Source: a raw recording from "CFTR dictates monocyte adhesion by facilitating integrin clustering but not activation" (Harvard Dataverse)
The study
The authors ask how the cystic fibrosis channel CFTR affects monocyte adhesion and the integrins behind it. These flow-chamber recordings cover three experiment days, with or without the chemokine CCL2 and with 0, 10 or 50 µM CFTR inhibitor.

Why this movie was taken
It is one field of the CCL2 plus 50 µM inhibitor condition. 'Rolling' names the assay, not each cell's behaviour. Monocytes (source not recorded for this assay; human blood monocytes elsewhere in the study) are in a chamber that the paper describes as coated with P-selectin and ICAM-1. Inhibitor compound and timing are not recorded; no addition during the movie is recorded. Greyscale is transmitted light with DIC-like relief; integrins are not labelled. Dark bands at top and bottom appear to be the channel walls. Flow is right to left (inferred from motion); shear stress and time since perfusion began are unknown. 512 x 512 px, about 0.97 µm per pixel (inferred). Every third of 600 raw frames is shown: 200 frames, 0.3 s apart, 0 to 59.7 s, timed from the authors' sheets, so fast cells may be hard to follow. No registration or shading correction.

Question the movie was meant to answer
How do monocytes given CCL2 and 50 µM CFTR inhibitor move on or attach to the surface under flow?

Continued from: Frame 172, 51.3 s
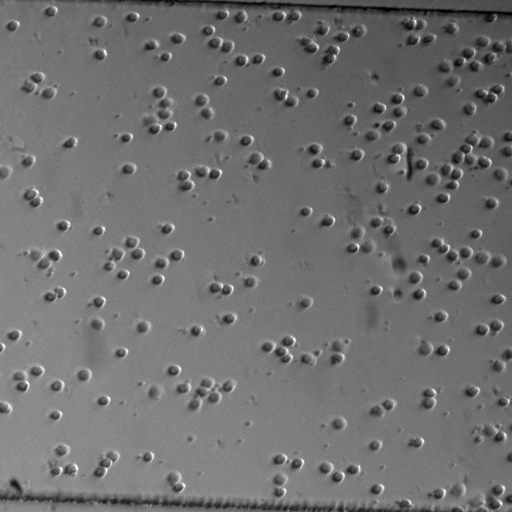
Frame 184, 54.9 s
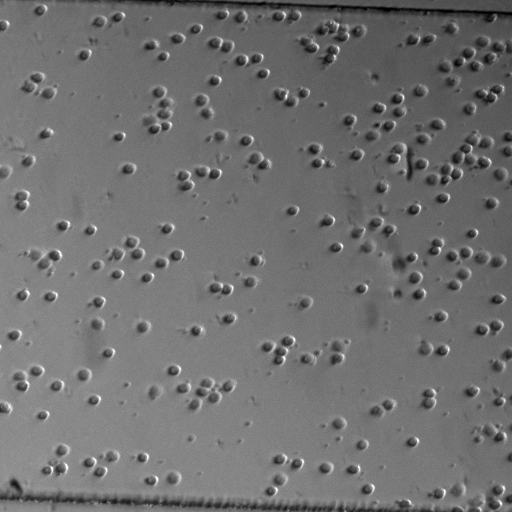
Monocytes can lose nearly all their grip without a neighbour's help, then regain it. On the downstream side, an isolated cell barely moves until 53.7 s, jumps about 12 µm by 54.3 s while turning faint, and is sharp again by 54.9 s, about 23 µm from its start and shifted sideways. It probably lifted briefly as its last P-selectin bonds failed, then re-tethered, which strengthens the release-and-recapture reading at 43.8 s.

Braking after contact looks similar. One of a touching pair appears to slip past its partner at about 30 µm/s between 51.9 and 52.5 s, then slows over about two seconds to a creep, as if bonds accumulate. Near the upper wall, a pair vanishes and two cells join a cluster about 80 µm downstream, probably the same ones. Near the lower wall, another cell is lost with no slow path leading away.

Isolated rollers mostly cover 8–15 µm. Most pale and many sharp cells hold, still round.

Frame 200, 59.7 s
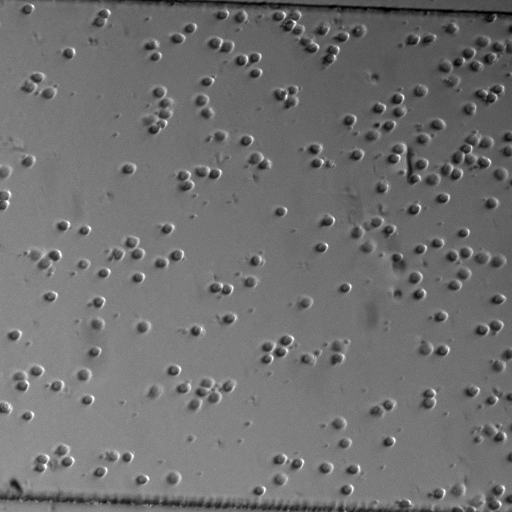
At the end of the minute, the monocytes are still both rolling and stably attached. Isolated rollers mostly cover 7–20 µm (about 1.5–4 µm/s), consistent with continued P-selectin bond turnover. The isolated cell that seemed to re-tether just before 54.9 s is gone by 55.2 s, so its new grip lasted less than a second. At the downstream edge, another isolated cell jumps about 14 µm by 55.8 s, then slows to about 3 µm/s before leaving view, as if fresh tethers caught it.

Just above it, two touching monocytes travel about 17 µm side by side. Cell-to-cell bonds could couple them, but similar drag would also keep them together. Near the upper wall, two cells creep along a cluster, then leave it together between 57.3 and 57.9 s and lodge against an attached pair, some 30 µm from where they began.

Many pale and sharp cells hold, still round. Under CCL2 and inhibitor, adhesion therefore stays mixed and partly reversible, with no visible spreading; control fields are needed to tell whether CFTR inhibition limits integrin arrest.

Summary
Monocytes cross a P-selectin and ICAM-1 floor in two states. In other work, PSGL-1–P-selectin bonds support rolling, and CCL2-triggered integrin activation lets LFA-1 hold ICAM-1. Most cells, pale and sharp, hold position, while about a quarter roll at first (24% in the first 10 s) and a fifth at the end (20%), at a steady median near 2.5 µm/s, probably as selectin bonds break and re-form. Rollers that leave are only partly replaced. Grip is often reversible. A cell leaves the central cluster near 20 µm/s and slows again (6.3–8.4 s), and another jumps at about 50 µm/s before lodging against neighbours (35.4–37.8 s). A cell still for some 40 s lifts off and lands about 90 µm downstream within 0.3 s (42.0–42.3 s). One isolated roller fades and is lost by 34.5 s; another jumps, blurs and sharpens again downstream (53.7–54.9 s), but is gone by 55.2 s. Anchored cells resist passing traffic and repeatedly shed or slow their neighbours. No cell visibly spreads.

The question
Partly answered. Under CCL2 and inhibitor, most monocytes stay attached for the minute (compare 0.0, 26.4 and 59.7 s), while others roll, pause, jump or disappear (8.4, 34.8, 43.8 and 54.9 s). No isolated roller was seen to convert to lasting arrest, and a few long-still cells let go (about 11, 28, 41 and 46 s). Most attached cells were in place at the start, so how they arrested is unseen. In other fields of the same day, 77% and 87% of cells roll without CCL2, 13% with CCL2 alone, and 48% and 59% in two more CCL2 plus inhibitor fields. CCL2 thus seems to favour holding, and more cells roll with inhibitor, as weaker arrest would predict. Fields vary widely, however, only one CCL2-only field was compared, and shear and perfusion time are unknown. Integrins are unlabelled; in other work, CFTR-deficient monocytes activate integrins but cluster them poorly (PMC13685610), which this movie cannot test.

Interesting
1. Anchored monocytes are both release and braking sites (8.4, 18.3, 37.8 s). They may lift cells off the floor, shelter them or bind them. The pattern is well supported, the mechanism uncertain; isolated cells also burst (16.8 s). Block L-selectin or PSGL-1 and compare sparse with dense seeding, adding flow modelling.

2. Pale, often larger cells almost all stay fixed: in the paler half only about 3% roll, against 46% of the sharper half. This could reflect subset, slight flattening or poor health. I am confident of the association, not its cause. Label CD14, CD16 and viability, image the contact area, then raise shear.

3. Rolling speed does not drift (medians 2.3–2.7 µm/s in every 10 s) although rollers become fewer. Gradual integrin engagement should slow rollers or stop some, so those still rolling may be cells that CCL2 has not switched on, or whose integrins grip too weakly. Confidence in the steady speed is good, in the reason low. Repeat with β2-integrin blockade or pertussis toxin and an integrin-activation reporter on the rollers.

